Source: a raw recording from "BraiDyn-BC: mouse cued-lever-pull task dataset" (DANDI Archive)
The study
An open collection linking wide-field calcium imaging of mouse cortex to behaviour over 15 sessions of learning to pull a lever for water. The same mice were also imaged at rest and, after training, under anaesthesia during sensory stimulation.

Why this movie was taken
It is one of the sensory-stimulation recordings, not chosen for what it shows. Head-fixed, anaesthetised male, VGluT1-Cre::Ai162, 135 days old; GCaMP6s in excitatory neurons, imaged through intact skull, reports population activity, not single cells. Olfactory bulbs at top, visual cortex at bottom, left hemisphere on the left (mirroring or rotation not excluded). Left panel: blue-excited fluorescence, fixed contrast. Right panel: blue minus violet dF/F against each pixel's 25th percentile in this clip, -3.5% (black) to +9.9% (white); some blood-flow signal may remain on vessels. 199 frames, 0 to 59.4 s, about 0.3 s apart, each averaging 9 raw frames, so fast events are blurred. Excerpt of a longer recording; spatial scale not recorded. Right-side stimulus (logged as whisker, type uncertain): 3.8-4.8, 30.9-31.9, 56.2-57.2 s. Flashing light to left eye: 17.9-18.9, 45.1-46.1 s. No behavioural video.

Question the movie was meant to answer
Does cortical activity change around each stimulus, where and on which side, and what activity occurs between stimuli?

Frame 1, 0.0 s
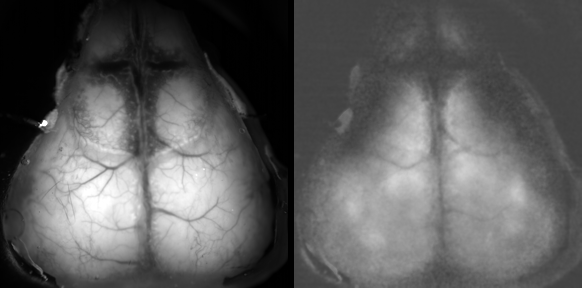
The dorsal cortex of an anaesthetised mouse is being filmed through the skull: frontal motor areas behind the olfactory bulbs, somatosensory cortex laterally, retrosplenial cortex along the midline and visual cortex at the back. Excitatory, VGluT1-lineage neurons carry GCaMP6s, which brightens as calcium enters spiking cells, so each patch sums many cell bodies and their neuropil. Surface veins and the midline sinus absorb light and appear dark. Whisker and retinal signals reach cortex through the thalamus, mostly crossing the midline, so the right-side stimulus should drive left somatosensory cortex and the left-eye flash right visual cortex, if the image is not mirrored. Anaesthesia often replaces waking patterns with slow, widespread alternation between active and silent states.

No stimulus has yet been given in this clip, but the cortex is already active. Calcium signal is several percent above its low reference level across both hemispheres, strongest in medial frontal cortex, in paired patches behind it and in lateral, probably somatosensory, patches. The far anterolateral cortex stays near baseline. This rough bilateral symmetry suggests spontaneous network activity coordinated through callosal or shared thalamic input, probably an anaesthetic up state. One frame cannot show whether it is rising or falling, and residual blood-flow signal could contribute.

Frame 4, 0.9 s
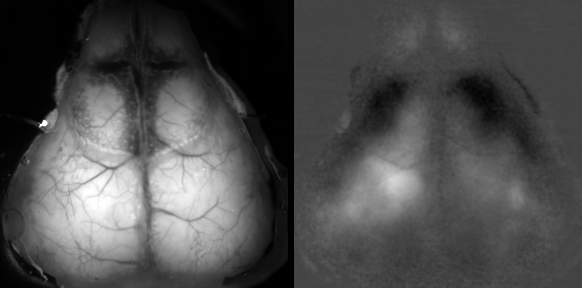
The spontaneous active state peaks and then collapses before any stimulus, so this is the network ending its own burst. Calcium rises slightly until 0.3 s in medial frontal, somatosensory and visual cortex, while anterolateral frontal cortex on both sides is already sinking and is below its reference level by 0.6 s. By 0.9 s visual and retrosplenial cortex drop back towards baseline, and medial frontal cortex fades, more on the right. In other transgenic GCaMP6s mice the signal halves in about 0.4-0.65 s (PMC4177405), so so steep a fall suggests that most excitatory cells stopped firing nearly together, probably as an up state gave way to a down state.

The shutdown is uneven. A left parietal patch, probably limb or trunk somatosensory cortex, stays near 7% while its right counterpart falls from 6% to 2% between 0.6 and 0.9 s, and activity extends from it toward the lateral, possibly barrel, cortex. Local recurrent excitation may be sustaining it, so the earlier symmetry has broken.

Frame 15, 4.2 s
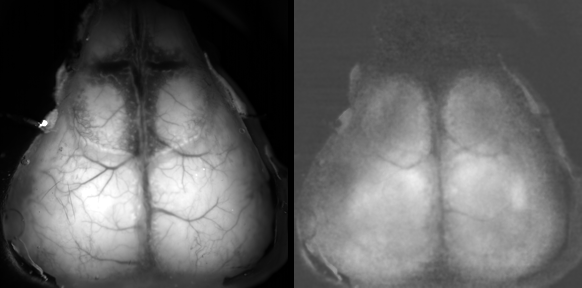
The cortex keeps cycling between activity and relative quiet, and the first right-side stimulus (on at 3.8 s) lands on this moving background. Calcium rises broadly at 1.5 s and falls by 2.1 s, leaving only paired somatosensory patches active; by 2.4-3.0 s the right parietal patch matches the left, so the left excess of 0.9 s has gone. Anterolateral frontal cortex, deeply low at 0.9 s, brightens by 3.6 s while lateral visual areas stay low, so frontal silence was a phase of the cycle. Recurrent excitation and thalamocortical loops probably drive these alternations.

From 3.9 to 4.2 s calcium climbs across both hemispheres, including visual and retrosplenial cortex. Parietal somatosensory cortex is equally active on the two sides (about 7%), and the right lateral patch, already visible before the stimulus, is at least as bright as the left, so a crossed tactile response does not show. Left lateral visual cortex rises most, from -0.8% to 5.8%, against 4.4% on the right. The stimulus may have triggered a widespread up state, or merely coincided with one.

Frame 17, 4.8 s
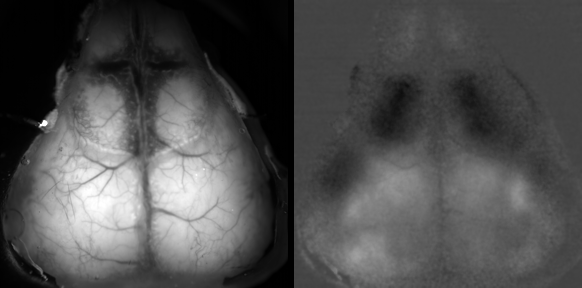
The anaesthetised cortex leaves its widespread active state even though the right-side stimulus is still on. Calcium falls in frontal, parietal, retrosplenial and right visual cortex together from 4.2 to 4.5 s; frontal motor cortex, which had been less active, is simply the first to cross below its reference level, at 4.8 s, while parietal and posterior cortex fade but stay above it. Most excitatory cells are probably entering a down state. In ketamine-anaesthetised mice delta-band activity travels from frontal to visuoparietal areas (PMC5648115), but no clear front-to-back order is resolved here at 0.3 s per frame.

Against this decline, left lateral visual cortex keeps rising, from 5.8% to 7.1% at 4.5 s, then falls to 4.1%, while its right counterpart only falls, from 4.4% to 3.1% and 1.0%. This is the largest left excess in visual cortex so far, and a right-side stimulus with a visual component would produce it, although a single spontaneous wave could too. The right lateral somatosensory patch remains nearly as active as the left, so a crossed whisker response is still not evident.

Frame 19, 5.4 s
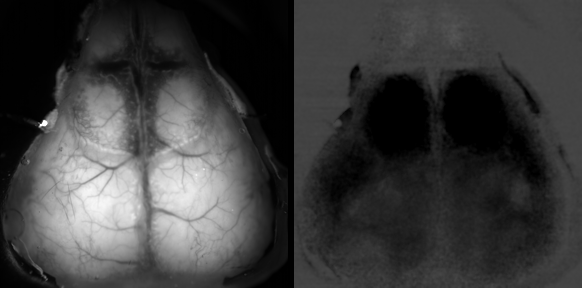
The whole dorsal cortex now sinks into a deep quiet phase, just after the right-side stimulus ends at 4.8 s. By 5.1 s retrosplenial and most visual cortex are near their reference level, and by 5.4 s nearly all cortex is below it, with both frontal motor areas at or beyond the display floor. Most excitatory cells have probably stopped firing together in a down state, as recurrent drive collapses and the calcium left from earlier spikes clears. Frontal cortex goes lowest, but every region has been falling since 4.5 s or earlier.

The right lateral somatosensory patch and left lateral visual cortex hold out longest, both still distinct at 5.1 s and only faint at 5.4 s; the left parietal band fades too. If the left visual rise was evoked, it was brief.

The frontal bone edges darken with the frontal cortex beside them, while the bone edge beside visual cortex falls much less, as visual cortex does. These edges therefore probably carry light scattered from neighbouring tissue, and do not show a global optical fault. The blue-excited fluorescence itself drops by 6-7% over frontal cortex, so the silence is not created by the blood-flow subtraction.

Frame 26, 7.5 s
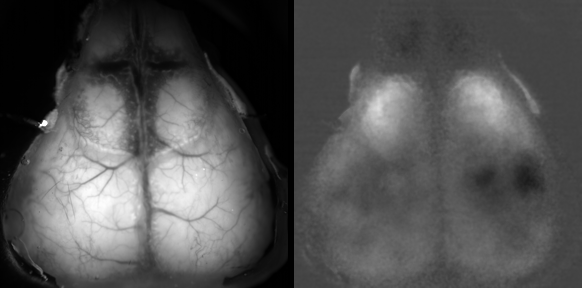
The cortex leaves its silent phase from the back forwards. Frontal cortex stays at the display floor at 5.7 s while paired lateral visual areas already brighten; by 6.0 s calcium is up across visual, retrosplenial and medial parietal cortex, reaching about 3% in the lateral visual areas. The posterior areas then fade by 6.6-6.9 s as anterolateral frontal cortex reactivates on both sides, strengthening to 5-7% by 7.5 s. This sequence fits a spontaneous wave moving forward, probably carried by corticocortical and thalamocortical excitation. No flash was given, and the bilateral pattern begins about 0.9 s after the right-side stimulus ended without a left bias, so a delayed sensory response seems less likely.

Two right somatosensory patches become deeply low by 6.9 s and still lag at 7.5 s, while their left counterparts recover more. The more lateral one lies near the patch that outlasted the previous active state, so its cells may now be refractory, though a delayed blood-volume change could also lower it. The frontal rebound is as large in the blue-excited fluorescence alone, so it is probably mainly neural.

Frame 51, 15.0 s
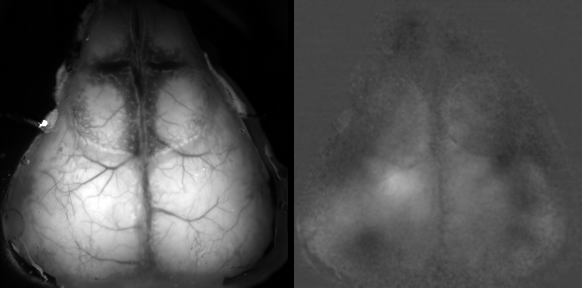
With no stimulus in this interval, the anaesthetised cortex keeps generating its own activity, shifting between a paired anterolateral frontal pattern and a medial-posterior one. Frontal calcium is high at 7.5 s and again at 8.7 s, when medial cortex falls to its reference level. By 9.9 s retrosplenial, medial visual and medial frontal cortex are active instead. Frontal dominance returns from 11.1 s and lasts, with interruptions, until 14.4 s: at 12.0 s nearly all cortex joins in a broad surge, and at 12.9 s most of it falls quiet. It fades by 15.0 s. Callosal and thalamocortical loops probably recruit each network bilaterally, and the changing regional balance is hard to explain by one global optical or blood-volume change.

The left parietal, probably limb or trunk somatosensory, patch repeatedly exceeds its right counterpart and is the strongest area at 15.0 s (5.4% against 1.6%). Because this bias needs no stimulus, left-sided activity there is weak evidence for a crossed response. The deeply low right somatosensory patches at 7.5 s largely recover by 9.9 s, consistent with temporary refractoriness.

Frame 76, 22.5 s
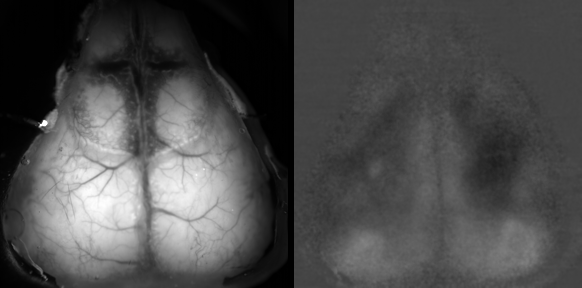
The visual cortex now gives the strongest response so far. Lateral visual areas are below reference on both sides at 17.4 s, begin to rise at 18.3 s during the left-eye flash (17.9-18.9 s), first on the right, and reach more than 9% on both sides at 19.5 s, where the display saturates. The left side leads briefly at 18.9-19.2 s, but the right patch becomes larger and lasts longer: 6.9% against 4.1% at 20.1 s, before both fade by 21.3 s. The later right bias fits the crossed retina-thalamus-cortex pathway; the strong left activity may come from light reaching the other eye, uncrossed fibres or callosal input. Outlasting the flash argues against stray light and fits recurrent firing plus slow GCaMP6s decay. Bilateral visual activity without a flash reached only about 3% at 6.0 s, so coincidence is less likely, though this is one trial.

The paired parietal somatosensory patches peak earlier, around 16.5 s and again left-biased, so that burst is spontaneous. Anterolateral frontal cortex is already low at 17.4 s, dips deeply at 18.6 and 20.1 s with a brief recovery between, and is active at 21.3 s, probably continuing its own cycle.

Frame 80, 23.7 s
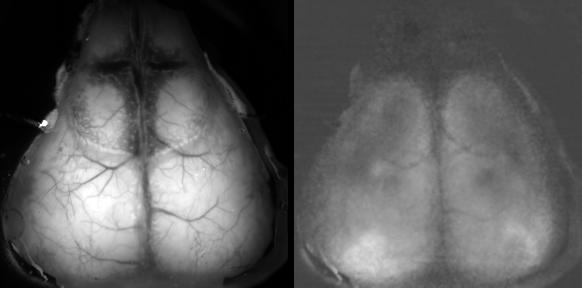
The anaesthetised cortex assembles a new widespread active state with no stimulus, about 4 to 5 s after the flash ended. Paired visual activity at 22.5 s ebbs by 22.8 s; then anterolateral frontal and lateral visual cortex brighten on both sides by 23.1 s while retrosplenial and medial parietal cortex stay low. Anterolateral frontal cortex peaks at 23.4 s, and calcium fills in toward the midline by 23.7 s as that frontal activity eases. Near-simultaneous frontal and posterior onset suggests distant sites recruited together, perhaps by the thalamus or long-range corticocortical axons, rather than one front-to-back wave.

Paired parietal somatosensory patches, deeper and broader on the right, recover last, probably because their cells remain in a down state. A small left focus beside its patch stays active throughout.

Visual cortex reaches 7.3% on the left and 4.5% on the right without any stimulus. A one-sided visual patch therefore does not by itself prove a sensory response; the flash response was stronger, above 9% on both sides, and longest on the right.

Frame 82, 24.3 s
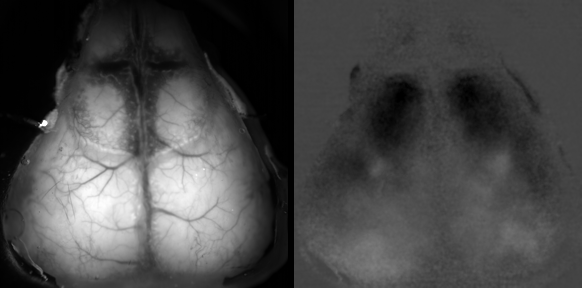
The active state collapses within about 0.6 s, front first, with no stimulus nearby. Anterolateral frontal cortex, already easing at 23.7 s while the rest still rose, drops below reference on both sides by 24.0 s and lateral somatosensory cortex falls with it, while medial frontal, retrosplenial and posterior cortex stay active. By 24.3 s the silence has deepened across both frontal motor areas and the rest has faded to near or just above reference. Frontal excitatory cells probably enter a down state first and may withdraw long-range excitation from areas behind. A collapse without input also means that the shutdown at 4.5-5.4 s need not have been caused by the right-side stimulus.

The small left somatosensory focus outlasts its surroundings, and a matching right focus now stands out, perhaps held up by local recurrent or thalamic drive. Both lateral visual areas also retain weak activity, and the left bias there narrows to less than one point. The paired parietal patches blend in mainly because neighbouring cortex falls to their level.

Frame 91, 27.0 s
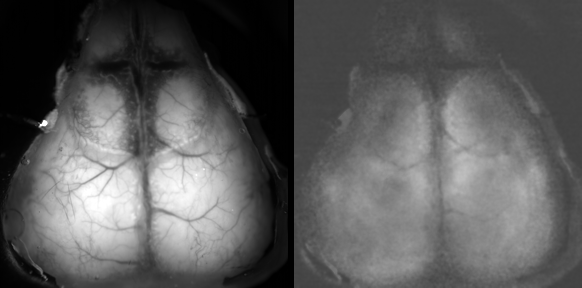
With no stimulus since the flash, the anaesthetised cortex restarts from its lateral and frontal regions, falters, then enters another widespread active state. By 24.6 s frontal silence is lifting and paired lateral, probably barrel or secondary somatosensory, patches are active while retrosplenial and parietal cortex fall. At 24.9 s a band of activity joins these patches to anterolateral frontal cortex on both sides, while parietal, retrosplenial and medial visual cortex sink below reference, a clear opposition of front and back. Calcium then spreads to the midline and posterior cortex at 25.5 s, drops widely at 26.1 s, and returns medially and posteriorly at 26.4 s before nearly all cortex is active at 27.0 s. Frontal and medial networks are probably recruited separately, then together.

The paired parietal somatosensory patches stay near or below reference from 24.9 to 26.4 s, through one complete rise and fall of their surroundings, and only then largely fill in. Their cells may be refractory or receive weaker thalamic drive. The left patch now lags more, whereas the right did at 23.7 s, so neither side is consistently slower.

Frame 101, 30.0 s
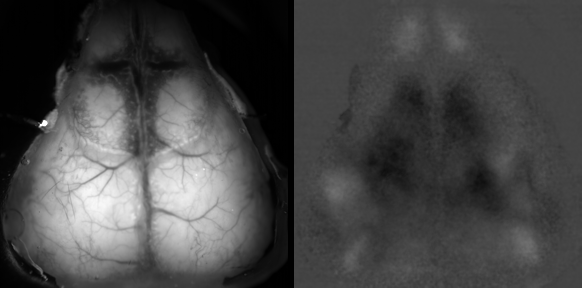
With no stimulus in this interval, the anaesthetised cortex loses its frontal activity, rebuilds a strong medial and posterior active state, then falls quiet. By 27.6 s anterolateral frontal cortex and the paired parietal somatosensory patches are low, but midline and visual areas remain active. These strengthen by 27.9 s, the parietal patches join them by 28.5 s, perhaps rebounding after their silence, and at 28.8 s parietal and lateral somatosensory cortex reach 8-9% on both sides in the strongest widespread peak so far.

Anterolateral frontal cortex stays low throughout this peak, so frontal silence alone does not shut down the areas behind it, weakening my explanation at 24.3 s. By 29.4 s activity falls broadly while frontal signal rises slightly above reference; by 30.0 s medial frontal and parietal cortex are low, so this collapse is not front-first.

The left lateral, probably barrel, patch and paired lateral visual patches outlast it. That left focus precedes the next right-side stimulus, so its mere presence afterwards will not show a response. Both olfactory bulbs brighten from 27.0 to 28.5 s, alongside the cortex, and stay up as it falls, perhaps from mitral and tufted cells.

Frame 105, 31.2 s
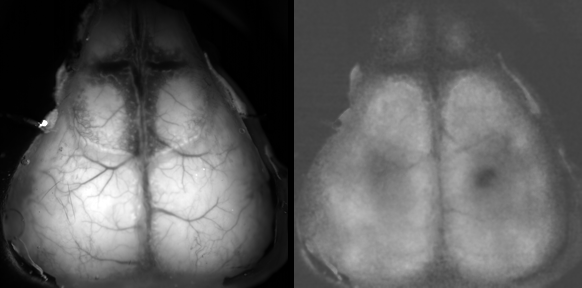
The right-side stimulus (on at 30.9 s) again lands on a cortex already waking from its silent phase. By 30.3 s calcium returns to medial frontal cortex, more on the left, and to visual cortex, strongest in the right lateral patch. By 30.6 s frontal and posterior networks are active on both sides. Posterior cortex ebbs at 30.9 s while frontal cortex strengthens, then almost the whole dorsal cortex rises by 31.2 s. Left lateral visual cortex rises most, from 1.2% to 5.1%, and overtakes the right, which had led until then. A widespread surge also followed the first stimulus, so thalamic input may be tipping a primed network into an up state, but similar surges occur unprompted.

The left lateral, probably barrel, region is now stronger than the right, as a crossed pathway predicts, although that bias predates the stimulus. The right parietal somatosensory focus stays low while its left counterpart mostly recovers by 30.9 s, too early to credit to the stimulus; its cells may still be refractory.

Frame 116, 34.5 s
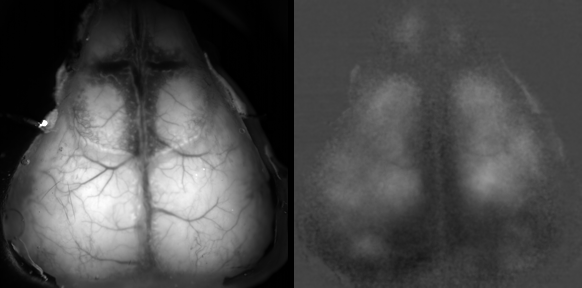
The left lateral visual cortex now gives the most one-sided response so far, pointing to a visual component in the right-side stimulus (30.9-31.9 s), whose type is uncertain. Its excitatory cells, level with the right at 31.2 s, jump to 7.9% at 31.5 s while the right stays at 4.2%, peak near 9.7% around 32.4 s, as high as after the left-eye flash, and fade by 34.5 s. The left excess lasts about 2 s. It repeats the left excess at 4.5 s and reverses the late right bias after the flash, as crossed retinal input would; a spontaneous patch at 23.7 s was weaker. The left lateral, probably barrel, patch strengthens to 7.5% by 32.4-33.3 s against about 5% on the right, perhaps from crossed whisker input or spread from visual cortex; its earlier presence leaves this uncertain.

Anterolateral frontal cortex meanwhile falls quiet, deepest at 33.0 s, then reactivates by 34.5 s as retrosplenial and most visual cortex quieten. This resembles the earlier spontaneous alternation. The right parietal focus, the weakest area at 31.2 s, becomes the most active, consistent with recovery from refractoriness.

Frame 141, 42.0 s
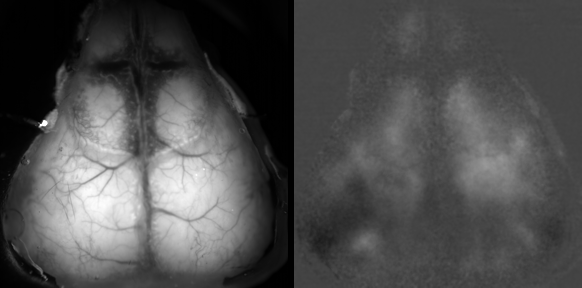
With no stimulus in this interval, the anaesthetised cortex keeps alternating between its anterolateral frontal and medial-parietal networks. Activity falls to a patchy low by 35.7 s, leaving the left lateral, probably barrel, patch prominent; at 36.3 s medial, parietal and lateral cortex surge while anterolateral frontal cortex is low, and at 36.9 s frontal cortex and the left parietal somatosensory patch are active. At 39.6 s only anterolateral frontal strips remain high, but by 40.8 s medial frontal cortex and both parietal patches are strongly active while those strips are at or below reference. This regional reversal argues against a uniform optical or blood-volume change, and callosal or shared thalamic drive probably pairs the hemispheres.

The pairing is loose in parietal cortex: the left patch leads at 36.9 s, but by 42.0 s it has faded while the right stays active and extends laterally, so local recurrent excitation probably sets how long each side lasts.

A small left lateral visual patch reappears at 38.4 and 42.0 s, well after the right-side stimulus. It reaches under 2%, against almost 10% after the stimulus, so such weak spontaneous patches do not account for that response.

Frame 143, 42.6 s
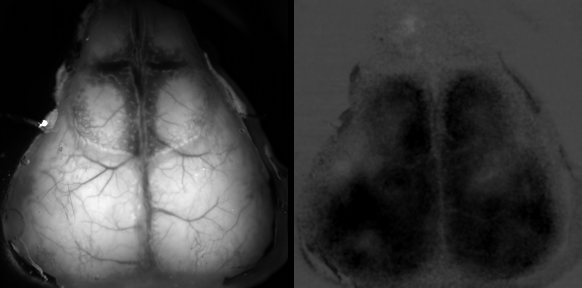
The whole dorsal cortex falls into its deepest overall silent phase so far within 0.6 s, with no stimulus since 31.9 s, so the network is again ending its own active state. Retrosplenial and visual cortex and the left parietal and lateral somatosensory areas drop below reference first, by 42.3 s, while right parietal and adjoining lateral somatosensory cortex stay active; by 42.6 s both frontal areas are also deeply low. This posterior and medial lead supports the 30.0 s evidence that shutdown has no fixed front-first order.

The right parietal patch and a left lateral somatosensory band in front of the barrel region remain less depressed than their neighbours, probably through residual calcium or local recurrent firing. The left barrel region itself is among the most depressed areas, and the left lateral visual patch nearly disappears.

The left olfactory bulb is still slightly above its reference level although cortex is not, so its cells are not simply following this cortical cycle. The midline sinus changes far less than cortex, arguing against uniform dimming. The speed does not need an optical explanation: GCaMP6s signal in other transgenic mice halves in about 0.4-0.65 s (PMC4177405).

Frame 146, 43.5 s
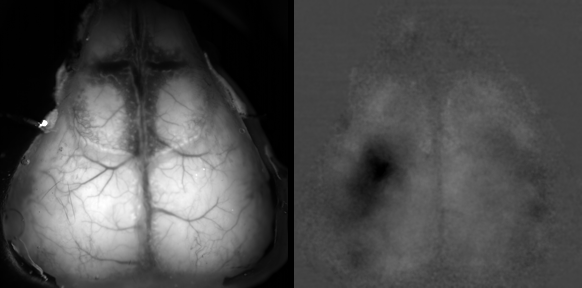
The anaesthetised cortex climbs out of its silent phase from the back forwards, as after the 5.4 s silence, and again without a stimulus. At 42.9 s both frontal areas sink further while medial parietal, retrosplenial and visual cortex already begin to recover. By 43.2 s these posterior areas are near reference, with medial frontal cortex lagging, and by 43.5 s most cortex on both sides is modestly above it. Posterior recurrent or thalamic excitation probably restarts first and recruits frontal networks, although its lead is only one or two frames.

The left parietal somatosensory region stays deeply silent, its broad low zone shrinking to a compact core at the display floor, while its right counterpart, active longest before, blends into the recovery. This one-sided hold-out suggests local refractoriness or inhibition, although a focal blood-volume change could add to it.

The left olfactory bulb signal fades as cortex recovers, the opposite direction, so at this moment the two do not rise together.

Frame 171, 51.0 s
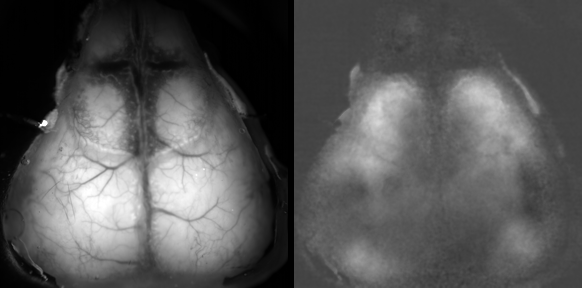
The visual cortex again responds strongly to the left-eye flash (45.1-46.1 s), and does so from a quiet network. After the 43.5 s recovery most cortex falls silent again at 44.1-44.4 s, and at 45.3 s frontal and somatosensory areas are deeply low. By 45.6 s calcium is rising across posterior cortex on both sides, more on the right, and by 46.8-47.4 s it has concentrated into paired lateral visual patches, the right one about twice as large and at the display ceiling. Both fade through 48.6 s. With two flashes each followed by a strong rise that lasts longest or is largest on the right, a crossed retina-thalamus-cortex response is convincing, with substantial activity on the left too. The peak after flash offset probably reflects recurrent firing plus slow GCaMP6s kinetics.

The left parietal somatosensory silence lifts gradually and incompletely, while right lateral somatosensory cortex, deeply low since 45.3 s, is again at the floor at 47.1 s with medial frontal cortex. These silences begin before or apart from the visual rise, so the ongoing cycle explains them better than inhibition spreading from visual cortex. Anterolateral frontal cortex dominates by 49.8 s as retrosplenial and medial visual cortex quieten. Weak visual patches at 51.0 s lack a clear right bias.

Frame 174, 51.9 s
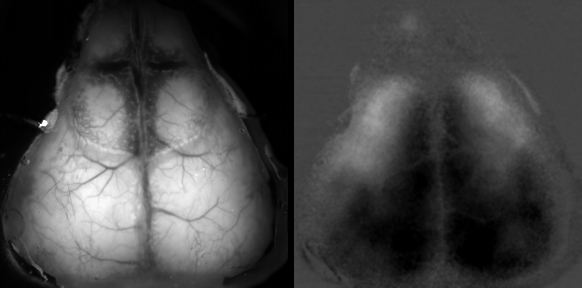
The posterior and medial cortex shuts down within about 0.6 s while anterolateral frontal cortex stays active, with no stimulus since the flash ended at 46.1 s. Medial visual cortex falls first, further on the right, by 51.3 s. Retrosplenial and parietal cortex follow by 51.6 s, as the lateral visual patches fade, and by 51.9 s the silence has reached medial frontal cortex, with many areas at the display floor. This back-to-front shutdown is the reverse of 23.7-24.3 s, further evidence that down states have no fixed origin.

Frontal excitatory cells, with an adjoining left anterior somatosensory band, probably sustain themselves by local recurrent or thalamic drive: their signal is still above 7% on the left at 51.6 s, but dims to about 4% by 51.9 s. The right lateral visual patch remains slightly less depressed, perhaps through residual calcium.

The midline sinus and veins change less than cortex, arguing against uniform dimming, although blood-volume change could deepen the drop. The left olfactory bulb stays about 1% above its reference level while cortex quietens, so its cells do not take part in this collapse.

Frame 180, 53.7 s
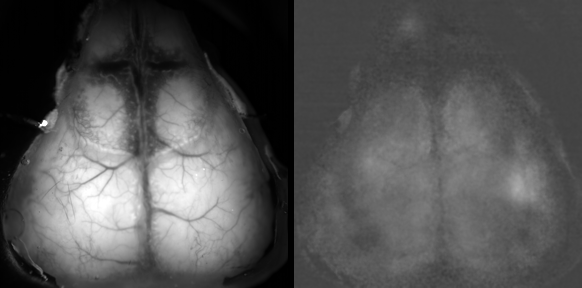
The posterior cortex makes a faltering exit from its silent phase, with no stimulus since 46.1 s. Most areas return to near reference by 52.5 s, but visual cortex on both sides then sinks again, deepest at 53.1 s, while frontal activity strengthens and reaches further into medial frontal cortex. By 53.4 s the frontal areas fade as posterior cortex recovers, leaving most regions modestly active at 53.7 s. This push-pull fits two alternating networks.

The right lateral, probably barrel, cortex becomes the strongest area by 53.7 s (4.2% against 1.3% on the left), after appearing as a faint focus at 52.5 s and re-emerging at 53.4 s. It overlaps the area that was deeply low at 47.4 s, so its cells may be rebounding through local recurrent excitation. This right bias precedes the next right-side stimulus by 2.5 s and is therefore spontaneous.

The left olfactory bulb signal changes little, staying within about 0.4-1.0% through both the posterior silence and the recovery.

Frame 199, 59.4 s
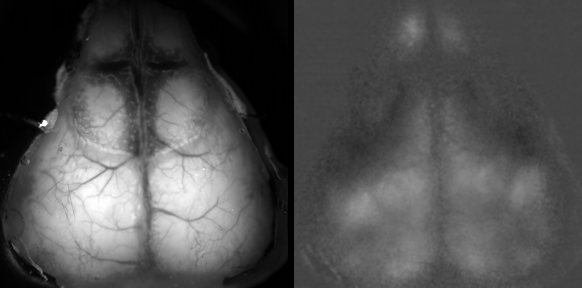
The third right-side stimulus (56.2-57.2 s) lands on a network already rebuilding its active state. After a medial, parietal and right lateral surge at 54.0 s, calcium falls below reference across medial cortex by 54.9 s, while anterolateral frontal strips, the right lateral, probably barrel, patch and both lateral visual patches stay active. By 55.5 s medial parietal cortex is recovering. The right visual patch leads at 56.1 s, 5.7% against 3.9%, so visual onset cannot be credited to the stimulus.

After it the side reverses. Left lateral visual cortex climbs to the display ceiling, 9.8% against 7.5%, at 56.7 s, and keeps a lead of about 2.5 points through 57.9 s. Left takeover has now followed all three right-side stimuli, which makes a crossed visual component likely; a crossed whisker response remains unproven, since lateral somatosensory activity is bilateral and its left excess, though present at 56.7 s, is no larger than at unstimulated times.

Parietal somatosensory cortex, low at 57.3-57.9 s, fills in by 58.5 s as visual activity wanes. At 59.4 s paired parietal and lateral patches persist beside quiet anterolateral frontal cortex, so spontaneous alternation continues. Both olfactory bulbs step up at 56.7 s with this surge and stay bright, perhaps through separate olfactory or breathing-linked drive.

